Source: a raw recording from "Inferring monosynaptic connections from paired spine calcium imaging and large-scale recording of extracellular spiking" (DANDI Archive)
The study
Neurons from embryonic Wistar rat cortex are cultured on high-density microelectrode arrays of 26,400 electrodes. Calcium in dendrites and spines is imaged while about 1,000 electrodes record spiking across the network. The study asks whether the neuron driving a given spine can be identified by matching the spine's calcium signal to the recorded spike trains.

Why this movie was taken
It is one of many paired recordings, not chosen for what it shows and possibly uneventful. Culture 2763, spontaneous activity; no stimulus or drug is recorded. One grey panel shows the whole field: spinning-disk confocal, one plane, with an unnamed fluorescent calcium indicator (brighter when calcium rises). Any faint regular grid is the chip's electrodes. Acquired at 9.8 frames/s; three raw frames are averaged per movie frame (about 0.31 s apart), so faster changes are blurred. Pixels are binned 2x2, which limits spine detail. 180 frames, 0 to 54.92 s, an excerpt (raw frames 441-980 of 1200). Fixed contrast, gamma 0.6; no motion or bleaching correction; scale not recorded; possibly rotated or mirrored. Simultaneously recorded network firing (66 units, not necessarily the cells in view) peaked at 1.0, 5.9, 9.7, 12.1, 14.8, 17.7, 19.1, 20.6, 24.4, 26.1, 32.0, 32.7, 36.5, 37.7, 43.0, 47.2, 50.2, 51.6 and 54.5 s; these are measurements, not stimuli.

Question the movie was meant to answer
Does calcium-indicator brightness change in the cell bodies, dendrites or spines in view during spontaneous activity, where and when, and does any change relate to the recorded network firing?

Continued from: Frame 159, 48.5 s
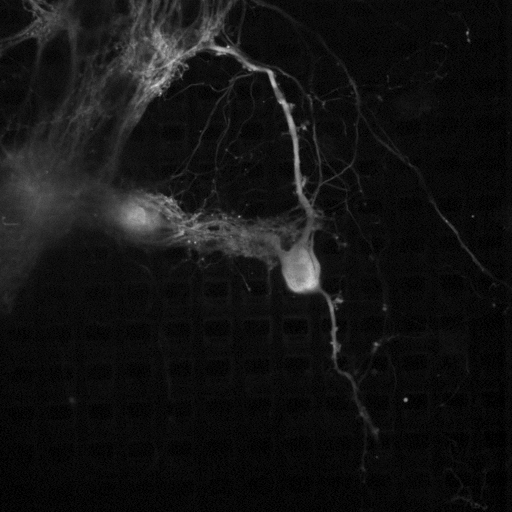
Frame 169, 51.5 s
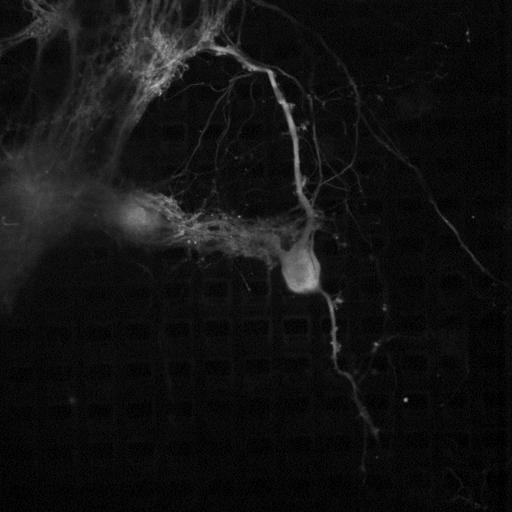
The cells clear the calcium left by the 47.2 s burst, and the 50.2 s network peak evokes only a faint, local response. The two somata lose the most from 48.5 s and are within about 6% of rest by 50.0 s. The thick dendrite, its spines and the fine processes, which had less left to clear, are at rest by about 49.5 s.

At 50.3 s a strand in the mat gains about 17%, with weaker gains in neighbouring mat fibres, and the focused neuron's soma and dendrites rise by a few per cent, outlining the cell faintly. Almost all of this is gone by 50.6 s, and the blurred soma and fine open-ground processes do not join. A single spike or subthreshold drive in the focused neuron would fit so small and brief a rise, but scattered light is not excluded. Most of that network peak therefore probably came from neurons outside the view, or drove these cells weakly. The focused neuron had about 3 s to recover, so a pause of that length is not enough to make it join fully.

By 51.5 s calcium is near rest, with no clear response yet to the 51.6 s peak.

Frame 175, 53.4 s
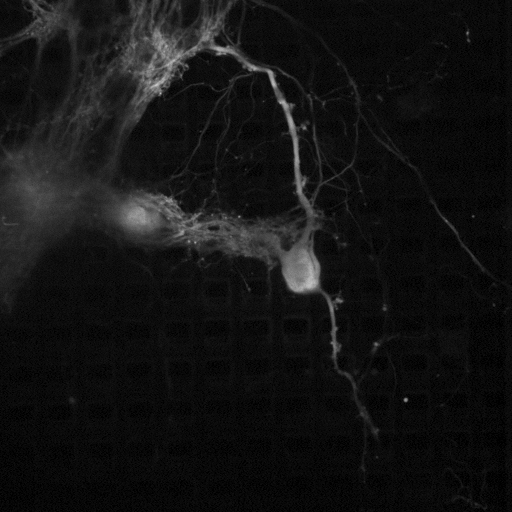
The network fires another strong shared burst, and this time the whole focused neuron responds. Its soma and both dendrites go from near rest at 51.5 s to about three or four times that level at 51.9 s, just after the 51.6 s peak, together with the mat, the bundle, the blurred soma and the distal arbor. Several action potentials probably opened voltage-gated channels throughout the cell, with synaptic input contributing. The spines again rise with the shaft, and the soma's centre again lags its rim.

These cells responded barely or not at all at 50.2 s yet load strongly 1.4 s later, so that peak did not leave them refractory. Their own last large response was at 47.2 s; recovery may therefore depend more on each cell's own activity than on network timing, although the near-miss at 14.8 s shows recovery is not sufficient.

The mat, the bundle and the thinner dendrite lose about 60 to 70% of their gain by 52.2 s. The thick dendrite loses slightly less, though it is clipped at its peak, and the distal arbor and the beaded branch between the bundles, which keep more than 60%, may have gone on firing longest. At 53.4 s the two somata remain 20 to 30% above rest, while dendrites and most neurites are within about 10%.

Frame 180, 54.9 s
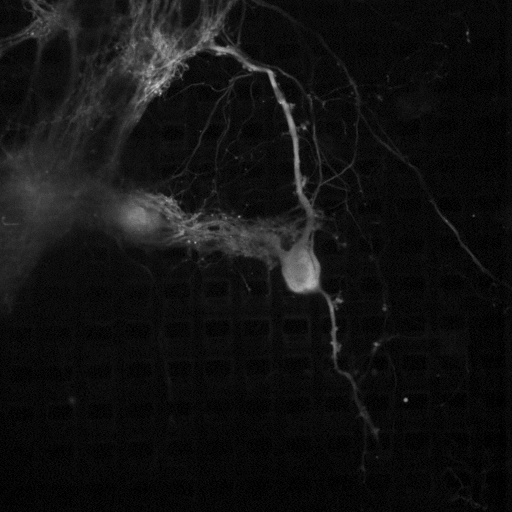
The cells clear the calcium left by the 51.6 s burst, and the 54.5 s network peak recruits the focused neuron weakly. The blurred soma dims steadily from 53.4 to 54.9 s. At 54.6 s the focused neuron's soma and both dendrites rise together by about 8 to 10%, and a strand in the mat by nearly 20%; the dendrites are falling back at 54.9 s while the strand stays raised. The gain outlines the whole cell, including the dendrite on open ground, and its neighbours are quiet, so it probably reflects one or very few action potentials. The blurred soma, most of the bundle and the fine processes do not join.

Across the movie, every calcium rise in the focused neuron large enough to be clear fell close to a network peak, but its size was graded, from three- to fourfold brightening through half-size and weak responses to none. Shared drive therefore probably raises its chance of firing without fixing how much it fires. Its spines mostly rose with their shafts, yet two or three sites on its thinner dendrite brightened when the shaft barely changed, notably at 4.0, 15.0 and 32.8 s. They are candidates for synaptic contacts, but spines and touching axonal varicosities cannot be told apart here, so no presynaptic neuron can yet be assigned.

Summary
Cultured cortical neurons excite one another into spontaneous bursts. Spikes probably open voltage-gated calcium channels, and pumps and exchangers then clear the calcium. The focused neuron brightened strongly through its soma and both dendrites, mostly to two to four times rest, at 6.1, 17.8, 24.5, 36.5, 37.7 to 38.0, 43.3, 47.2 and 51.9 s, with the mat, the bundle and the blurred soma. It rose by about half at 1.2 and 20.9 s, jumped again at 26.1 s while still clearing an earlier burst, rose by about 10 to 25% at 15.0, 32.2 and 54.6 s, and showed little or nothing around the 9.7, 12.1, 19.1, 32.7 and 50.2 s peaks.

A subgroup, comprising mat strands leading to the cell cluster and neurites in the bundle, was active without it, or far more strongly, at 4.0 to 4.3, 15.0, 19.0 and 32.2 s, faintly at 11.7 s, and alongside it at 20.9 and 26.1 to 26.4 s. Many fine beaded processes fired a second time at 32.8 s. Thin neurites shed most of their calcium within about half a second, whereas cell bodies took two to four seconds. Resting brightness was similar at 0.0, 17.5, 42.3 and 51.5 s, so the cells returned near baseline between bursts.

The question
The movie answers this largely. Calcium clearly changes in somata, dendrites and neurites, and every clear rise in the focused neuron falls within about half a second of a network peak, often in the frame containing it. The relation is incomplete: the 9.7 and 12.1 s peaks brought no rise in it, its response size did not simply follow the network count, and the 4.0 s flare matched no listed peak. With peaks so frequent, some matches could be chance.

Spines mostly rose with their shafts. On the thinner dendrite, however, one protrusion site gained about 30 to 45% at 4.0 and 15.0 s with the shaft at 0 to 11%, and was raised again at 19.3 s as the shaft fell. Two others reached 105 to 150% above rest at 32.8 s with the shaft at 5%. These could be synaptic signals in spines or active axonal varicosities touching the dendrite; at this resolution no presynaptic partner can be assigned.

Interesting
1. The subgroup's fibres and one protrusion site on the focused neuron brighten together (4.0, 15.0 and 19.0 s), usually without that neuron firing. The fibre may contact the dendrite there. I am confident the site recurs, but not whether it is spine or axon. Matching its times to sorted units, then stimulating the unit's electrodes with and without NMDA- and AMPA-receptor block, would test it.

2. The focused neuron's response is graded: weak at 32.0 s despite a strong network peak, moderate at 20.6 s, full twice at 36.5 and 37.7 s. Inhibition, sparse input or variable recovery could explain this; the cause is a guess. Patch recording during bursts, with and without GABA-A block, would separate them.

3. The focused soma's centre gains less than its rim as bursts rise (17.8, 36.5, 47.2 and 51.9 s), catches up within about 0.6 s, and stays filled longest after the paired bursts. Delayed nuclear calcium is likely, though the envelope itself need not be a barrier: in hippocampal neurons calcium crosses it without measurable delay (PMC1950097), so diffusion into a large soma may suffice. A nucleus-targeted indicator and faster imaging would test this.

